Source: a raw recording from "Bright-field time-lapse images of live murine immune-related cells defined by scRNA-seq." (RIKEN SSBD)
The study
Single live mouse cells were filmed in bright field, then isolated by an automated cell picker and profiled by single-cell RNA sequencing, which gave each cell its type. One set covers three cell lines (T cell, leukemia, hematopoietic progenitor), apparently imaged as a mixture (inferred from the file name); the other covers primary blood CD4+ T, CD8+ T and B cells.

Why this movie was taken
It is one of many recordings in a collection that pairs each cell's images with its sequencing-defined type; it was not chosen for a particular event. This cell was assigned to the T cell line. Greyscale transmitted light, Nikon Ti2-E inverted microscope, 20x objective, one focal plane; there is no fluorescent marker, and brightness is optical contrast that depends on focus. 30 frames, 1 min apart, 0 to 29 min. The field is a 32 x 32 µm crop, enlarged 4x to 0.08 µm per pixel, so fine detail is interpolated. The crop appears re-centred on the cell in each frame (inferred), so travel cannot be read. No treatment is recorded; medium, temperature and substrate are unknown.

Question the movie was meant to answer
What do the outline, surface and internal texture of this cell look like over 29 min, and do they change?

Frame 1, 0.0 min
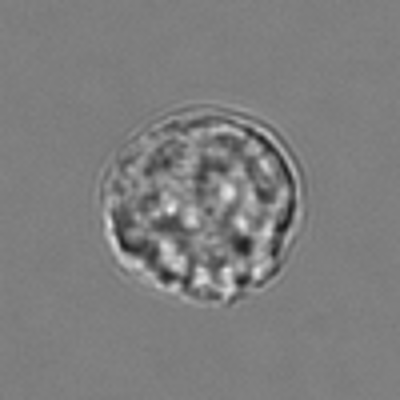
This T cell, from a mouse line by its sequencing profile, is rounded and unpolarised at the start. Lymphocytes hold such a shape with an actomyosin cortex under the plasma membrane, whose tension works against internal pressure. When that cortex becomes asymmetric, T cells in other settings extend a protrusive front and a trailing uropod, whereas local weakening or detachment of membrane from cortex produces blebs. Neither a front nor a uropod is evident here.

The cell is about 15 µm across, much larger than a resting blood T cell (roughly 6-8 µm in mouse) and in keeping with a growing, proliferating line. Its margin is smooth over most of the circumference but scalloped along one side, where small bulges and notches suggest membrane ruffles, folds or short blebs; one frame cannot separate these. The interior is coarsely granular, probably from vesicles, mitochondria and other organelles overlying a large nucleus. No nuclear boundary can be identified, and granule brightness depends on focus, so I would not assign organelles or a cell-cycle stage.

The continuous outline and textured interior give no clear sign of lysis, though they do not prove viability. With no recorded stimulus, the movie tests how stable this surface and interior are over 29 minutes.

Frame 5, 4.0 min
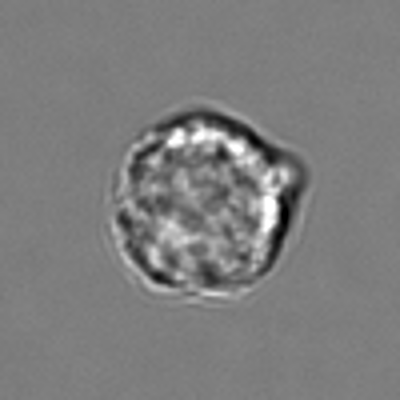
The T cell is remodelling its surface from minute to minute and, by 4 min, has broken its rounded symmetry with one local point. The scalloped side smooths over the first 2 to 3 min, so those folds or bulges were short-lived. A different stretch of margin becomes uneven at 2 min; by 3 min it carries a broad shoulder beside a flattened margin. In the last minute the margin on the shoulder's other side draws in by about 1 µm, which carves the shoulder into a point standing roughly 1 to 1.5 µm above its flanks. The tip itself lies no farther from the cell centre than the shoulder did.

The point therefore owes its shape at least as much to local withdrawal, probably cortical contraction, as to new protrusion. The raised part could be an actin-driven ruffle or small pseudopod, or what remains of a broad bleb; rolling could also change its profile. A single point does not establish a migratory front, and no uropod is visible.

The granular interior is rearranged in every frame, through organelle movement, rolling of the cell or both. The stronger rim contrast near the point may reflect local thickness or focus, so I would not read it as accumulated actin.

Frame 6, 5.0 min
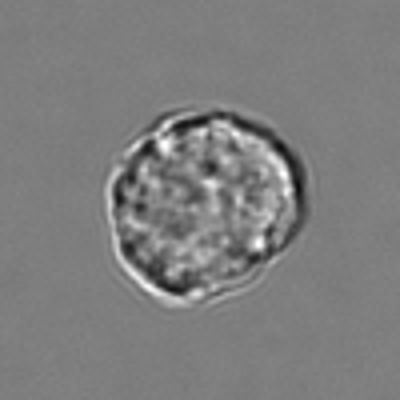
The T cell loses its point within a minute, so the asymmetry seen at 4 min was not the start of stable polarity. The margin there is now a nearly even curve, because the flanks on both sides have moved out by about 0.6 to 0.8 µm until level with the tip; the tip itself has hardly moved. Cortex that contracted beside the shoulder has probably relaxed and let internal pressure push the membrane back, or shallow blebs or ruffles have filled the flanks. The cell may also have rolled and changed the profile. Such a reversal within a minute suits any of these, so it does not settle what the raised part was.

The surface stays active elsewhere. Next to the former point, a granule-poor crescent 1 to 2 µm wide now separates the granular interior from the outer edge, and small notches mark the opposite flank. The crescent could be a thin membrane fold, a shallow bleb or the old shoulder seen from another angle.

The bright patches under the rim fade as the outline rounds, which supports reading them as thickness or focus effects.

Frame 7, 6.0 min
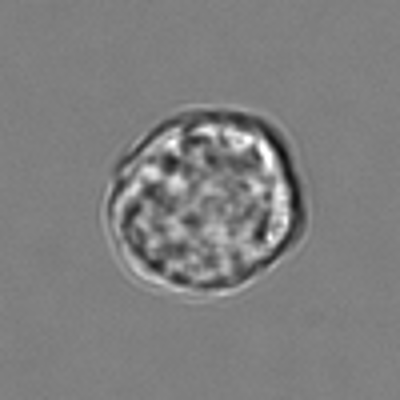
The T cell keeps its rounded, unpolarised form while its surface folds continue to turn over. The small notches on the flank opposite the former protrusion have flattened into a nearly straight edge, and the thin double contour along the lower margin has gone, so these folds lasted only a minute or so. A shallow corner remains beside a granule-poor band under the margin, which probably continues the crescent seen at 5 min. Persistence for a second minute fits a shallow ruffle or a slowly retracting bleb, in which cortex reassembles under the membrane and pulls it back, but neither can be identified here.

The granular interior has rearranged again, while overall cell size is little changed, giving no sign of marked swelling or shrinkage.

The bright band under the rim has strengthened although the outline stayed round, which weakens my earlier link between its fading and cell rounding; a focus shift, suggested by altered rim contrast around much of the cell, could explain it.

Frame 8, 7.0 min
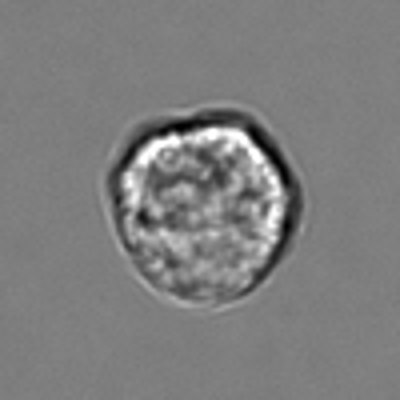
The T cell has pushed out the flank that was nearly straight a minute ago, so active remodelling now involves much of one half of its surface. That stretch bulges by roughly 1 µm and meets a neighbouring low lobe at a shallow notch, while the opposite margin stays smoothly curved. Broad, low lobes fit shallow blebs, where pressure lifts weakly supported membrane, or wide actin ruffles; rolling could also bring existing folds into profile. The shallow corner beside the former protrusion is still present, though blunter and slightly shifted, making it longer-lived than the other folds. Lobes spread over several sites still do not amount to a migratory front.

A ring 1.5 to 2 µm across appears beneath the bulging flank. It may be a vesicle or vacuole, but an out-of-focus granule can look the same. The bright band now follows most of the lobed half and the granules look finer, consistent with a further focus change, so neither shows a change in the cytoplasm.

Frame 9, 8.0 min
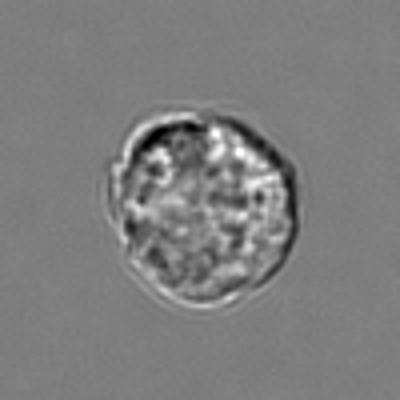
The T cell has reorganised the lobed half of its surface again: the broad bulges of a minute ago have settled into a more compact outline, and one stretch about 8 µm long now forms a smooth cap between two small steps in the margin. Lobes this brief fit a membrane that is repeatedly pushed out and drawn back by its cortex, though rolling could also bring a different part of the surface into profile. The rim contrast reverses along the cap but not on the neighbouring flank. Opposite sides of this cell already differed in that way at 3 and 5 min, with the brighter outer rim facing much the same direction, so uneven illumination combined with focus could explain much of it; a shallow bleb or fold at a different height remains possible.

The corner near the former protrusion is blunter still, and no front or uropod has formed. The granules are rearranged, and the ring seen at 7 min cannot be followed with confidence, which weakens the case for a stable vacuole. The cell stays close to 15 µm across, without marked swelling or shrinkage.

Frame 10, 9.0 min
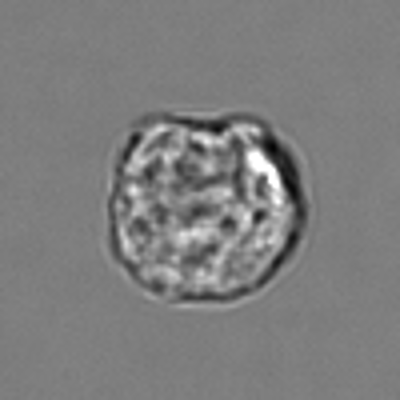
The T cell develops a shallow hollow where its smooth cap met the neighbouring flank, again within a minute. Two blunt shoulders about 8 µm apart now flank a dip about 1 µm deep. Most of that relief comes from the shoulders, which rise by roughly 0.4 to 0.9 µm, while the end of the cap between them sinks by no more than about 0.5 µm; the step on the neighbouring flank has smoothed out. Membrane pushed out as fresh low lobes on either side of a strip held by its cortex, with slight local contraction, would produce this; rolling could also bring an existing fold into profile. The flank near the former protrusion bulges slightly too, and overall size stays near 15 to 16 µm, so nothing suggests volume loss.

A dark line runs about 4 µm inward from near the dip, probably a surface fold or lobe edge. It does not cross the cell and has no matching indentation opposite, so it gives no evidence of a cleavage furrow.

Rim contrast is now similar around most of the cell, as a focus change would produce, so it says little about the height of the folds.

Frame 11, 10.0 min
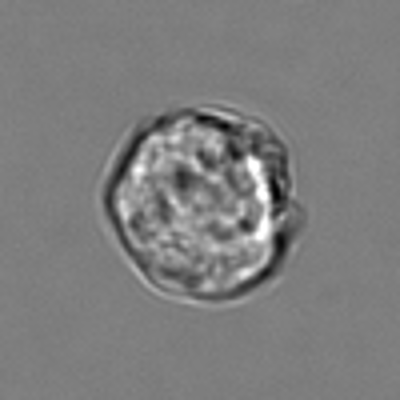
The T cell has filled the hollow seen a minute ago and now carries a wrinkled membrane crescent on the neighbouring flank, its most elaborate surface structure so far. The crescent is about 9 µm long and up to 2-3 µm wide, with a faint outer edge, several fine internal contours and a small pale flap, about 1.5 µm across, at one end. Overlapping actin ruffles would produce this folded look more readily than one smooth bleb, though a cluster of small blebs, or folds rolled into profile, could too.

The opposite margin is smooth, with straighter stretches meeting at a blunt corner, so the surface is clearly lopsided. One frame does not make the crescent a migratory front, and no uropod is visible.

The bright band now lies inside the crescent, against the granular body, so it probably marks a real step in thickness as well as focus. The dark inward line has gone, supporting a transient fold, and cell size stays near 15 µm.

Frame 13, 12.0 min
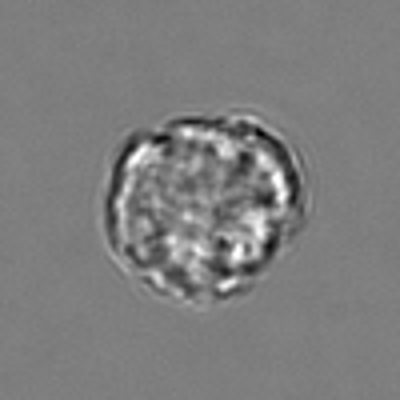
The T cell dismantles its wrinkled crescent within a minute, so those folds did not mature into a migratory front. By 11 min that flank is compact and ragged, while a blunt point about 1 µm high rises on the neighbouring margin and the cell is slightly elongated, roughly 14 by 16.5 µm. By 12 min the point has gone and the cell is nearly round again at 15 to 15.5 µm, which fits the cortex redistributing shape without a marked volume change.

Surface irregularity now extends around much of the circumference: broad lobes meet at notches, and the lower margin, smooth at 10 min, is broken into small segments. Either activity has spread or rolling has brought the folded surface into profile; shallow blebs and ruffles both remain possible. A pale flap lies near the site of the one at 10 min, but it cannot be traced through 11 min.

The granules look finer centrally and coarser near the lower margin, which may reflect focus or overlying folds. The outline remains continuous enough to give no clear sign of rupture.

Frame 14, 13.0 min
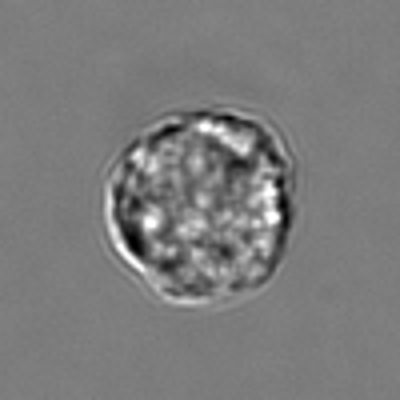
The T cell has drawn most of its lobes and notches back into a more continuous outline, so the widespread irregularity at 12 min was another brief state. The lower margin, broken into segments a minute ago, is now a smooth curve, and the pale flap is gone from its flank. Cortical tension pulling in shallow blebs or ruffles would do this, though rolling could also carry folds out of profile.

Remodelling has not stopped: the lower flank opposite the lost flap has flattened into a slightly hollow stretch, and a small step remains on the other side. The hollowed flank has a bright outer rim and the far side a dark one. The same side was bright at 3 and 5 min, before all this surface turnover, so the contrast probably comes from uneven illumination and focus rather than from the height of this edge.

Granules appear coarser, with a few bright spots and a patch about 4 µm long under the margin, possibly clustered organelles or overlying folds. Size stays near 15 µm, and no front or uropod has formed.

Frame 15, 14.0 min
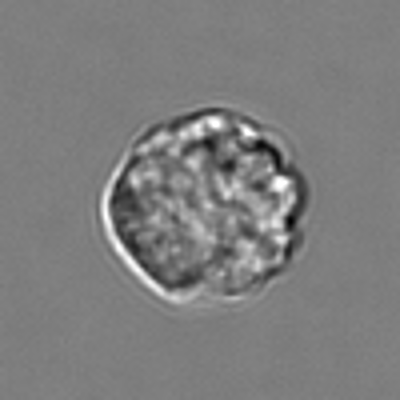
The T cell has sorted its surface into two unlike halves, with one flank smooth and the opposite flank thrown into lobes. The hollow seen at 13 min has filled into a nearly straight margin about 8 µm long, ending at a blunt corner, while the other side has pushed out by roughly 1 µm and broken into low lobes separated by notches. Above the largest lobe, a dark arc separates the granular body from a pale, granule-poor crescent about 1 µm wide. Membrane lifted off its cortex would look like this, so a shallow bleb is plausible, but a thin ruffle or overlapping fold would too.

Lobes confined to one side resemble 7 and 10 min, and both arrangements were gone within minutes, so I would not call this a front; no uropod is visible. The granules are finer beneath the smooth flank and coarser beneath the lobes, perhaps because folded membrane overlies them. The opposite rim contrast on the two sides keeps the direction it had at 13 min while the folds have changed, so it probably reflects illumination and focus and gives no evidence of rolling. The cell is about 16 µm across, too small a change to show swelling.

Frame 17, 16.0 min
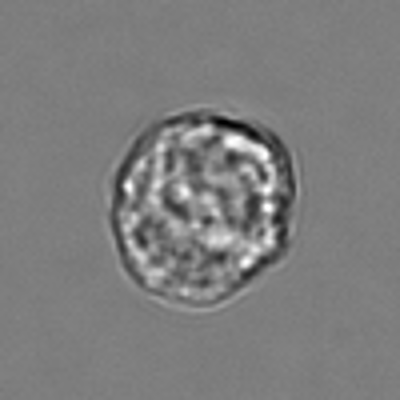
The T cell pushes its lobed side into a larger fold, then takes most of it back within a minute. By 15 min the pale crescent has become a squarish lobe about 6 µm long, with a thin, wrinkled double edge and a sharp notch separating it from a smoother lobe. Those fine contours favour a folded actin ruffle over the simple bleb I considered at 14 min, though clustered blebs remain possible.

By 16 min the cell is a compact oval, about 14.5 by 15.5 µm, probably because cortical tension has drawn the folds in. A granule-poor band 1 to 2 µm wide remains under the margin there; small bumps and a blunt corner mark the adjacent flank. This side has stayed irregular for at least three minutes, but no front or uropod has formed.

The granules are now similarly coarse in both halves, so their earlier difference was not a stable internal polarity. The rim contrast between the two sides has weakened without changing direction, as a focus change would do.

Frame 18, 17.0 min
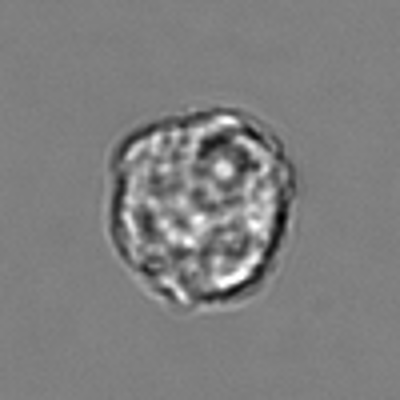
The T cell smooths its most irregular flank while new folds form elsewhere, so surface activity shifts rather than stops. The small bumps and blunt corner of 16 min have gone, and the flattened margin below them has filled out by roughly 0.5 µm into an even curve. The neighbouring granule-poor band is now a thin, double-edged wrinkle, as a collapsing ruffle or bleb might leave. On the opposite half, shallow dips and a sharp step break a margin that was smooth a minute ago. Local cortical contraction and membrane folding could produce these changes; rolling could too.

A bright, round spot about 1.5 µm across now sits inside a broken dark ring 4 to 5 µm wide. It could be a vacuole, a prominent nucleolus, or a lobe on the upper surface seen end-on. At 16 min this place held no such ring, though a smaller bright spot beside a short dark arc lay about 3.5 µm away. Either the structure has moved, by rolling or internal flow, or a focus change has revealed it; a newly made organelle is less likely. Cell size holds near 15 to 16 µm, with no front or uropod.

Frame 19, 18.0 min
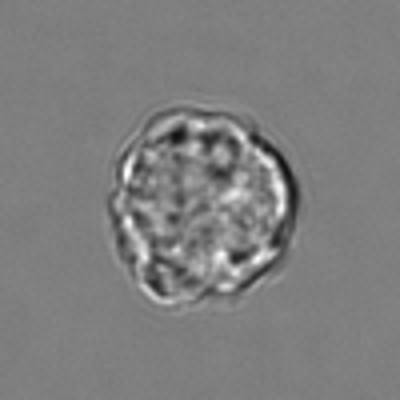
The T cell keeps pushing membrane out in one place while drawing it in elsewhere, now with low lobes around much of its outline. The dipped margin of a minute ago has risen by about 0.5 µm into a smooth cap about 9 µm long. The neighbouring double-edged wrinkle has gone, leaving an even curve, as expected if a small ruffle or bleb finished collapsing. The flank that had just rounded out is straight again, beside a notch and a lobe 5-6 µm wide, and a granule-poor crescent lines the next stretch. Shallow blebs or broad ruffles, pulled back by the cortex, would fit; rolling could also contribute.

A paler spot in a smaller, broken ring lies about 1 µm closer to the margin than the spot at 17 min. If it is the same structure, it has lasted a second minute, but its changed contrast still cannot separate a vacuole, nucleolus or surface lobe. Cell size is steady, and no front or uropod has formed.

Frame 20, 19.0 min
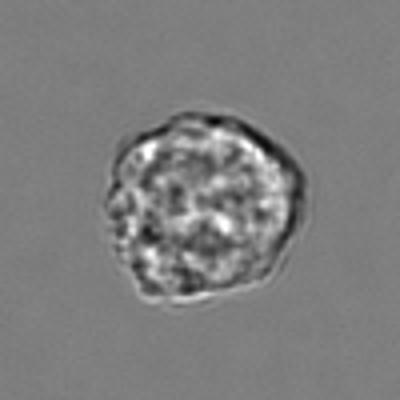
The T cell flattens its broad lobes and gathers one flank into much finer folds, so the scale of its surface relief changes along with its position. The notch between the lower lobes has gone, leaving a nearly straight margin about 9 µm long. The cap has sunk by roughly 1 µm on one side, while a blunt corner has risen beyond its other side. Cortical tension pulling in some regions as membrane is displaced elsewhere would explain this, though rolling could too.

The flank that carried the granule-poor crescent now breaks into a row of bumps and small loops, about 1 µm each, over some 6 µm. Slack membrane crumpling as a shallow bleb or ruffle retracts could produce them; clustered microblebs are also possible.

The ringed spot of 17 and 18 min can no longer be identified, which weakens the case for a stable vacuole or nucleolus. The granules look coarser, but focus or rolling could account for that. Cell size stays near 15 to 16 µm, with no front or uropod.

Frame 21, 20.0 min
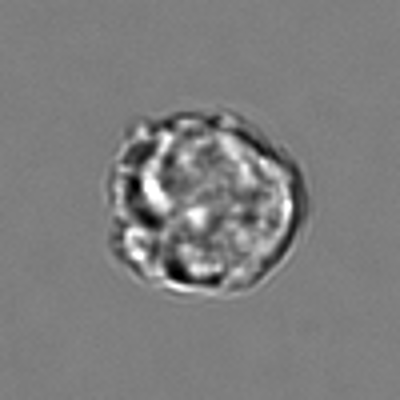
The T cell turns its row of small bumps into a larger fold, so membrane on that flank is being raised again. A crescent about 6 µm long and 2 µm wide now lies between a thin outer edge and a strong bright arc against the granular body. That arc probably marks a steep step in thickness, with focus adding to its contrast. A thin line crosses the crescent, and a hooked lobe about 2.5 µm across sits below it. These divisions fit a folded actin ruffle or adjoining blebs better than one open bleb, though rolling could also bring folds into profile.

At 19 min I favoured crumpling during retraction; this outcome makes early stages of a new fold equally plausible.

The neighbouring lower corner has drawn in by about 1.5 µm, and small bumps appear on the upper margin, while the far flank stays mostly smooth. Overall size holds near 15 to 16 µm, with no uropod, and the crescent is too new to call a migratory front.

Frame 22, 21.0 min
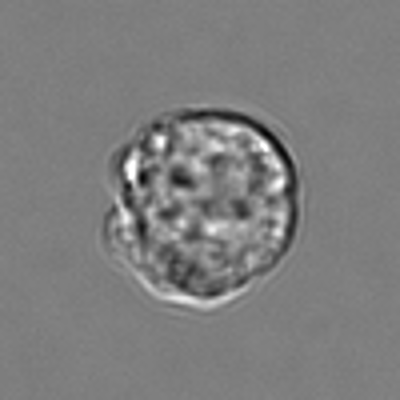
The T cell loses most of its large crescent within a minute, so this fold was also too brief to become a migratory front. Its outer edge draws in only slightly. Instead, granular material now occupies about 2 µm of the formerly clear band, up to a thin, kinked rim. Cytoplasm flowing back under the membrane as a bleb or ruffle collapsed could do this, but so could rolling that turned the fold out of profile.

Below a sharp notch, a pale lobe 4-5 µm long remains, set off from the body by a dark line; it probably continues the hooked lobe of 20 min, now slightly further out. The far flank has lost its corner and the upper margin its bumps, giving one smooth arc, while a blunt point about 1 µm high rises on the lower margin. Membrane is therefore still being redistributed, with overall size near 15 to 16 µm and no uropod.

Coarser dark patches inside the cell may reflect focus or rolling.

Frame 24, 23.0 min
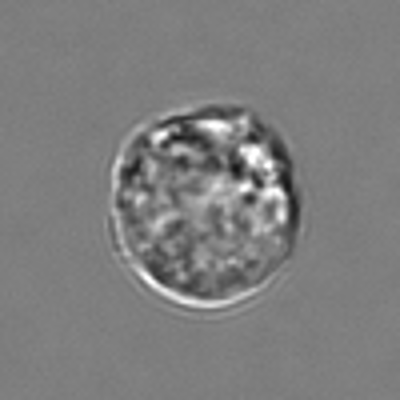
The T cell clears the folds from one flank while the uneven part of its surface shifts to the next stretch of margin, and then the next. By 22 min the pale lobe and its notch have gone, the blunt point has sunk into a smooth arc, and small bumps line the adjoining upper flank as far as a new notch. Beyond that notch lies a smooth, finer-grained segment up to 3 µm wide, cut off from the granular body by a thin straight line, probably a broad shallow lobe or overlying fold. By 23 min the bumps have smoothed and the line has gone, and a blunt corner and slightly broken margin lie further around in the same direction. From 21 to 23 min the most uneven stretch has moved about 60° around the cell. A travelling zone of cortical contraction and membrane folding could do this. Rotation of one folded patch could too, although the granules show no matching turn, and no single fold can be followed through all three frames.

Coarse bright and dark patches lie beneath the uneven margin at both times, while the opposite half stays finer-grained. Overlying folds or local thickness probably contribute to that texture, so it need not mean organelle clustering. The cell remains about 15 by 16 µm, with no front or uropod.

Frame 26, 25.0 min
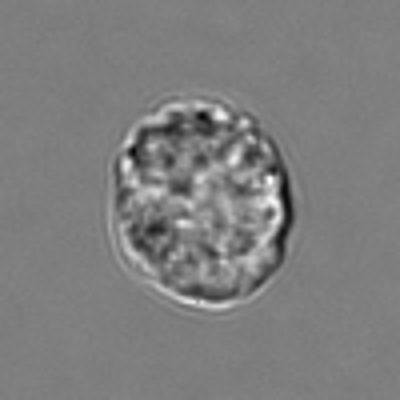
The T cell raises one blunt point and lowers it within a minute, so again no stable polarity follows. By 24 min the upper margin has risen about 0.6 µm into a peak, close to the blunt corner of 23 min, while one flank beside it has drawn in by about as much. Granular material with small loops fills the tip. A clear, newly formed bleb would usually exclude granules, so a folded ruffle or cortical squeezing of cytoplasm seems likelier, although overlying folds could give the same texture.

By 25 min a low, stepped cap replaces the point, beside a row of small bumps. A notch now bounds a paler, granule-poor lobe 4-5 µm long on the lower flank, probably a shallow bleb or fold. The most uneven margin stays on the upper side at both times, so the zone that shifted around the cell up to 23 min pauses here, and the lower lobe shows that folding is not confined to it. Neither point decides whether a cortical wave or rotation moved it.

The coarse bright patches fade by 24 min, supporting folds or focus over organelle clustering. The cell is slightly elongated, about 14 by 16.5 µm, with no uropod.

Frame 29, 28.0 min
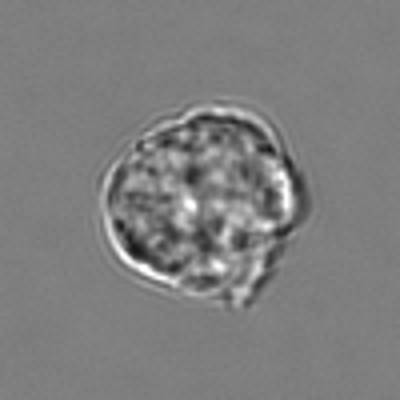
The T cell ends this interval with its most angular outline so far: a rounded bulge and a small ragged tip on either side of a drawn-in flank. The pale lower lobe merges into a smoother margin by 26 min, while the bumps on the upper flank become a narrow, beaded fold. By 27 min that fold is less distinct, the upper margin rises to a blunt peak and a corner forms low on the flank.

By 28 min the peak has broadened and the corner has sharpened into the tip. A sharp notch separates it from the bulge, whose granule-poor crescent is about 1.5 µm wide. Local cortical contraction could pull in the flank while membrane is raised beside it as a shallow bleb or ruffle; rolling could bring both into profile.

The uneven zone has moved on in the direction it took up to 23 min, past the beaded fold to the tip. Since 21 min it has gone more than halfway around the cell, at roughly 30° per minute, which favours a circulating zone of folding over scattered events.

The tip may be a crumpled fold or a retraction remnant. It has no elongated cell body or clear opposite front, so I would not call it a uropod. Overall size, about 16 µm, suggests shape redistribution rather than marked swelling or shrinkage.

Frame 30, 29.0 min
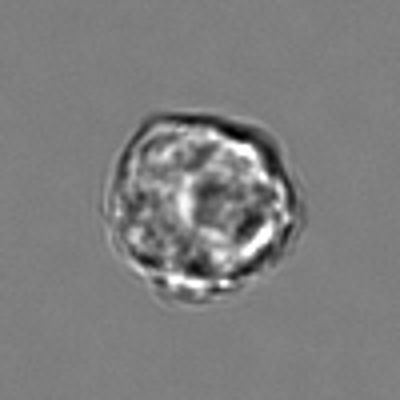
The T cell takes back its angular shape within a minute and ends the movie nearly round, about 15 to 15.5 µm across, so the ragged tip of 28 min was a brief fold rather than the start of a uropod. The tip has drawn in by more than 1 µm, to the level of the hollow flank beside it, and the sharp notch has gone. Membrane is raised elsewhere: a granule-poor band up to about 2 µm wide lines the upper flank, and a low lobe 6-7 µm long lies outside the granular body on the lower margin. Shallow blebs or ruffles drawn back by cortical tension would fit, as would rolling.

A pale streak about 4 µm long now edges a darker patch within the coarser interior. An overlying fold or a focus change could produce both, since the upper rim has also reversed contrast; they identify no nucleus or division stage.

Over 29 minutes, the cell's surface is restless but its size is steady. From about 18 to 28 min its most uneven side travelled almost once around the margin in one direction. The cell shows no lasting polarity, cleavage or clear lysis, although the sampling cannot separate blebs, ruffles and rolling.

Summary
A rounded T cell keeps its form through an actomyosin cortex whose tension resists internal pressure. Actin-driven ruffling or local release of membrane from the cortex can raise folds, and contraction can draw them back. This cell appears to cycle through such raising and withdrawal for the whole movie, though its actin, myosin and membrane are unlabelled.

It starts rounded, with one scalloped side (0 min). A shoulder is carved into a point by 4 min, mainly as the margin beside it draws in, and is lost by 5 min as its flanks fill out. A smooth cap at 8 min gives way to a hollow between two rising shoulders at 9 min, and a wrinkled crescent at 10 min is dismantled by 11 min. Lobes gather on one half at 14 min and grow at 15 min, but are mostly withdrawn by 16 min. Another divided crescent at 20 min largely disappears by 21 min. A ragged tip at 28 min is lost by 29 min, when the cell is nearly round again. From about 18 to 28 min the most folded side moves almost once around the cell in one direction. The projected diameter stays near 15 to 16 µm, with area varying by only about 2% (standard deviation) and brief elongation, and no lasting front, uropod or cleavage furrow appears.

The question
The movie answers this partly. The outline is rounded but changes within minutes, and the surface alternates between smooth arcs and lobes, notches or folds; 0, 8, 14, 20 and 29 min show this clearly. Overall projected size and the lack of sustained polarity are the stable features. The interior stays coarsely granular, but its pattern is almost entirely different from one minute to the next, and no nucleus or organelle can be identified. The brighter outer rim faces one direction throughout, whatever the folds do, so it is probably uneven illumination rather than cell polarity. Single-plane imaging cannot separate blebs, ruffles and rolling, or real internal rearrangement from focus. Re-centring hides travel, so absence of migration is not shown. Of three other cells of this line, one is comparably folded and two have smoother margins, so this appearance should not be taken as typical.

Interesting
1. Large folds usually last only one to a few minutes. This could mean rapid cycles of cortical detachment and repair, or of actin ruffling. In T cells with reduced Arp3, blebs expand over about 19 s and retract over about 32 s (PMC7028084), so a whole bleb could come and go between frames. I am fairly confident of the turnover in outline, but not of its mechanism. Imaging labelled membrane and F-actin every 1 to 2 seconds, with Arp2/3 or myosin II inhibition, would test it; annexin V and a viability dye would check for early death.

2. The folded side does not jump about at random. From 18 to 28 min it circulates at roughly 33° per minute, about one turn in 11 min, passing through the folds at 20, 22, 24, 26 and 28 min; earlier drift is less clear. The granules show no matching turn, which argues against simple in-plane rotation, although their pattern changes too fast to exclude other rolling. A circulating zone of cortical activity is possible: contraction waves travel around mouse blastomeres, but with periods of about 80 to 150 s (PMC8982894), far faster than this. Confidence in the one-way drift is moderate and in a wave low, from one cell. Membrane-bound beads would reveal rotation, and labelled myosin II a wave; ICAM-1 with chemokine would test whether polarity can stabilise.

3. Granules rearrange between minutes while size holds steady. Organelle transport, cytoplasmic flow, whole-cell rolling or focus changes could cause this; confidence in any one is low. Fast three-dimensional imaging of nucleus and mitochondria would separate them, since rolling would move both together.

